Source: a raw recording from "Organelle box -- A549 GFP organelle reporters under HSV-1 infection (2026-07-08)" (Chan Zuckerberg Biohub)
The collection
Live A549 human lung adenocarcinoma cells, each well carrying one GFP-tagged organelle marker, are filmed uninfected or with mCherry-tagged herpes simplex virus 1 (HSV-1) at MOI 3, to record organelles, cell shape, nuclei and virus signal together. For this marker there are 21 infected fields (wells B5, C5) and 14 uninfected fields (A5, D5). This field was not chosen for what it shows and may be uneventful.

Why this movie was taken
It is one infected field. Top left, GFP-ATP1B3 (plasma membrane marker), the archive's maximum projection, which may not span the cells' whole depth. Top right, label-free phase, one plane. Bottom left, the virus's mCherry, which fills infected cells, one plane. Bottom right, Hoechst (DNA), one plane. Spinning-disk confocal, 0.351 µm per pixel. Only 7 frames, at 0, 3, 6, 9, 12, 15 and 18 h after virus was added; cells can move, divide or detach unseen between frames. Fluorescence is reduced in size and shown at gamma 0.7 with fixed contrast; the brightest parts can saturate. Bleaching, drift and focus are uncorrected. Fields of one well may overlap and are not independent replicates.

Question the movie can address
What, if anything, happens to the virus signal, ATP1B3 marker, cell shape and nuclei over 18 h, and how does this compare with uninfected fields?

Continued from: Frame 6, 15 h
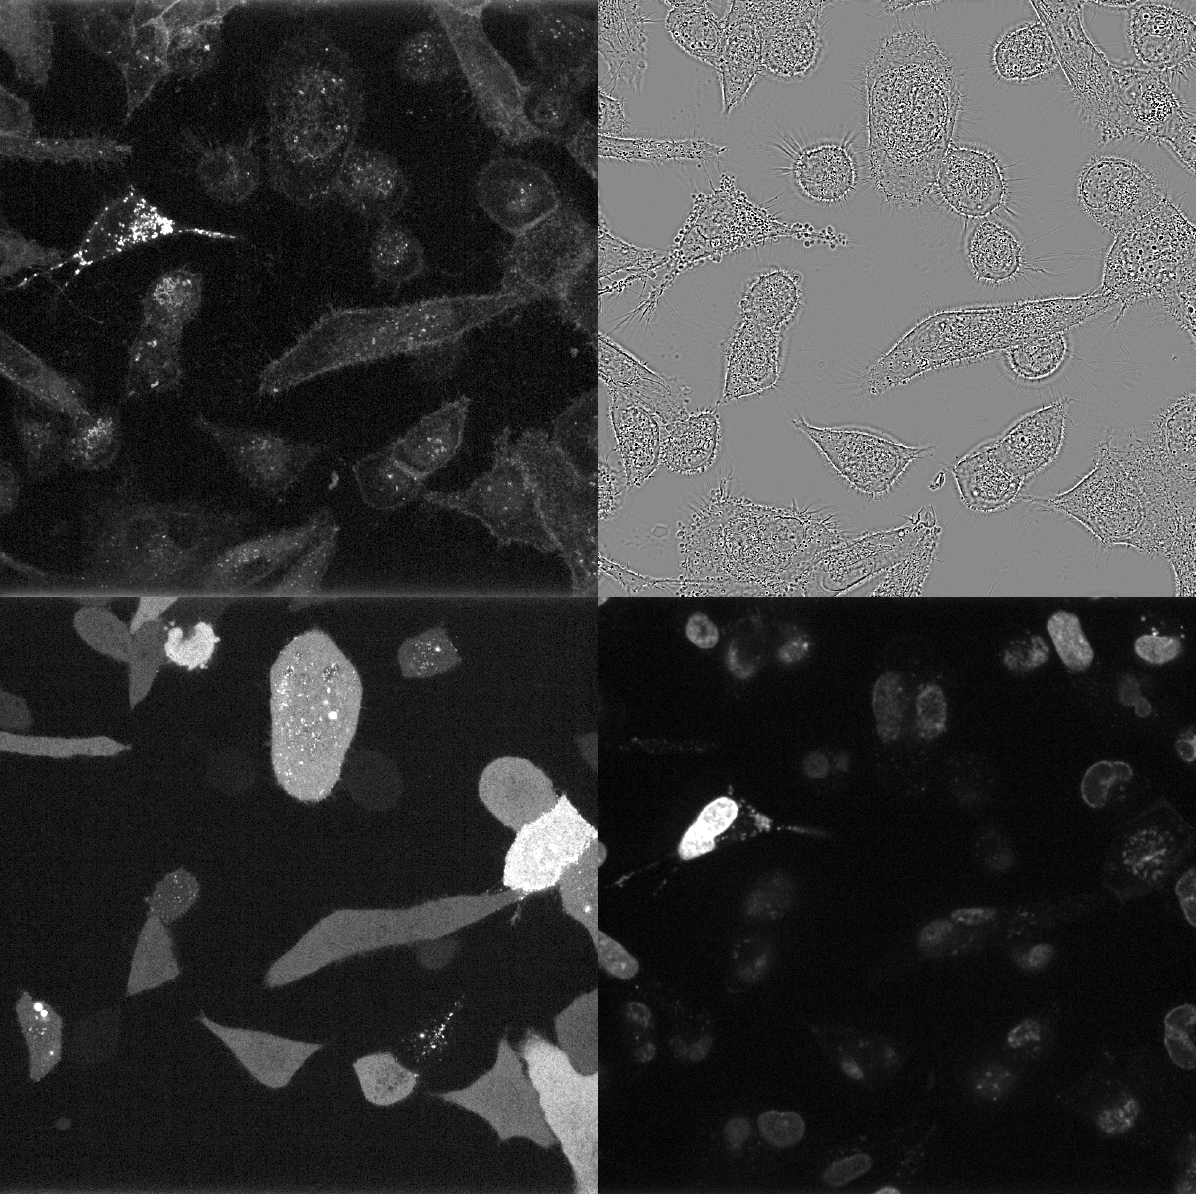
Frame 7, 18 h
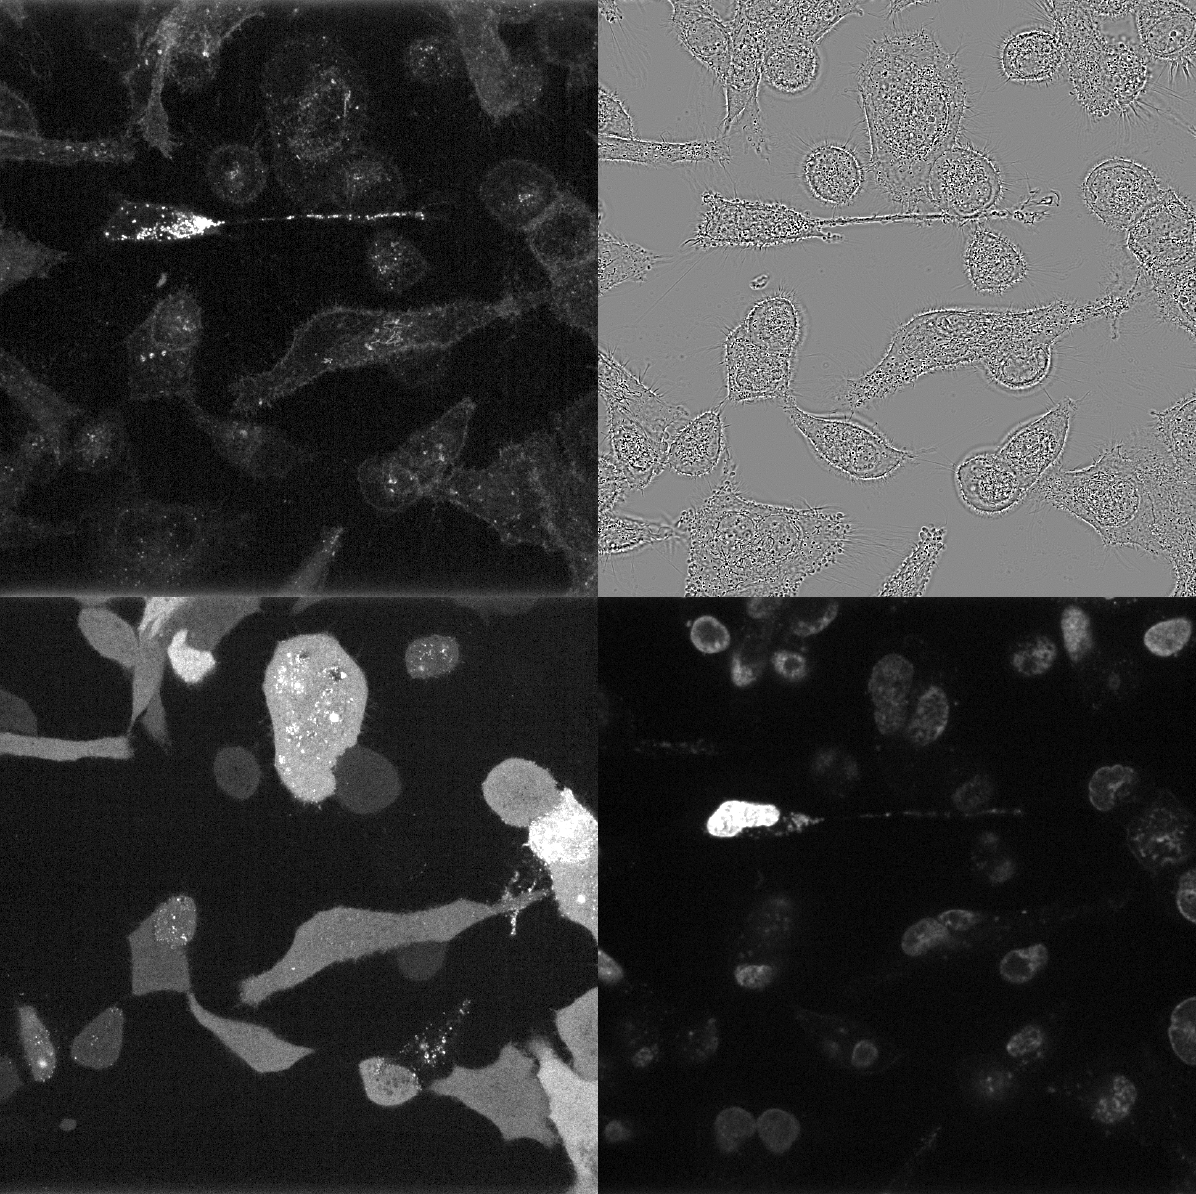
HSV-1 gene expression is still recruiting cells late in the movie, and about three quarters of the nuclei now lie in positive cells. The two upper-central rounded cells and a lower-left cell have gone from barely to clearly mCherry-positive. Slow primary infection and secondary spread remain inseparable, and the large flat lower cell is still dark.

Hollow or rim-like nuclei are now common: at least six positive cells show them, while uninfected nuclei stay solid and textured. This makes replication compartments displacing host chromatin a field-wide reading, although they are unlabelled.

The two-nucleus cell has more clustered mCherry bodies and now curves around its rounded neighbour. Their mCherry levels still differ sharply across the contact, so touching has not mixed their cytoplasm. The right-edge cell leaves beaded, mCherry-filled strands as its margin apparently retracts, and its chromatin is sparser and patchier.

ATP1B3 still marks margins but is down to about a fifth of its starting level, also falling in the dark flat cell. The mCherry-negative binucleate cell has extended a long beaded process carrying ATP1B3 and Hoechst puncta, consistent with shared endolysosomes. Uninfected fields have meanwhile closed into nearly continuous sheets, so the loss of contacts here goes with infection, even if not with each cell's reporter level.

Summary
HSV-1 delivers its DNA to the nucleus, where viral genes are expressed and replication can displace host chromatin. These A549 cells began as an incomplete monolayer with ATP1B3, a Na,K-ATPase subunit, at margins and contacts, and were already uneven. No mCherry was detectable at 0 or 3 h. At 6 h one cell was clearly positive and three were near detection; about five were clear at 9 h, and about three quarters of nuclei lay in positive cells by 18 h. Early positives brightened and several gained puncta, while onset stayed asynchronous, as known for HSV-1, where onset can differ by more than 3 h between cells (PMC5671993). From 9 h the right-edge cell's chromatin moved toward its nuclear rim and later broke into patches; its neighbour's became a hollow rim by 12 h, and at least six positive cells had hollow or rim-like nuclei by 18 h. These probably reflect replication compartments. The sheet meanwhile opened as cells rounded, narrowed or withdrew, mostly between 3 and 9 h, partly ahead of visible mCherry. Some positive cells nevertheless stayed spread or extended arms. ATP1B3 remained at many margins but fell to about a fifth of its starting level.

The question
The movie and three uninfected fields (one from well D5, two from A5) answer most of this. The virus signal clearly rises (6, 9, 15 and 18 h) and is absent from the uninfected fields. Those fields spread and close into nearly continuous sheets, keep dividing and gain nuclei, whereas this field loses contacts from 6 h and its nuclear count stays near 35. Two other infected fields, one from the same well, behave like this one, so the rounding and opening go with infection, though they do not match reporter level cell by cell. Uninfected nuclei stay solid; the hollow nuclei here are therefore convincing, but dim Hoechst in rounded cells may be loss of focus. ATP1B3 ends at about 17 to 19% of its start in the infected fields and about 57 to 93% in the uninfected ones, so bleaching alone cannot explain the dimming. Because the mCherry-dark flat cell dims too, it may be infected below detection or affected by its neighbours. In other epithelial cells HSV-1 lowers several plasma-membrane proteins (PMC7273502), and host shutoff is a possible route (PMC7925104); neither is tested here.

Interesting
1. A binucleate cell with intense ATP1B3 and Hoechst puncta stays mCherry-dark through 18 h, extending a long beaded process. It may be poorly permissive, stressed or simply uninfected. The dark state is clear; the cause is a guess. Lysosomal dyes, viral ICP4 staining and infection rates in similar cells would help.

2. The lower cell's partner gains mCherry puncta at 12 h, then a faint haze, a patchy nucleus and weaker ATP1B3 by 15 and 18 h. It may have taken up neighbour-derived material, but its own infection with mostly aggregated reporter is at least as likely. Confidence is low to moderate. Co-culture of reporter-infected cells with labelled uninfected cells, z-stacks and endocytosis inhibitors could test this.

3. Twice, a rounded and a spread cell are followed by one evenly mCherry-filled outline with two nuclei: near the top from 9 h and in the central elongated cell from 12 h. Fusion is possible, but touching at 18 h left a rounded neighbour's mCherry distinct, so contact alone is insufficient. Confidence is moderate. Minute-scale z-stacks, two-colour cytoplasmic mixing and blocking viral gB or gH could test it.

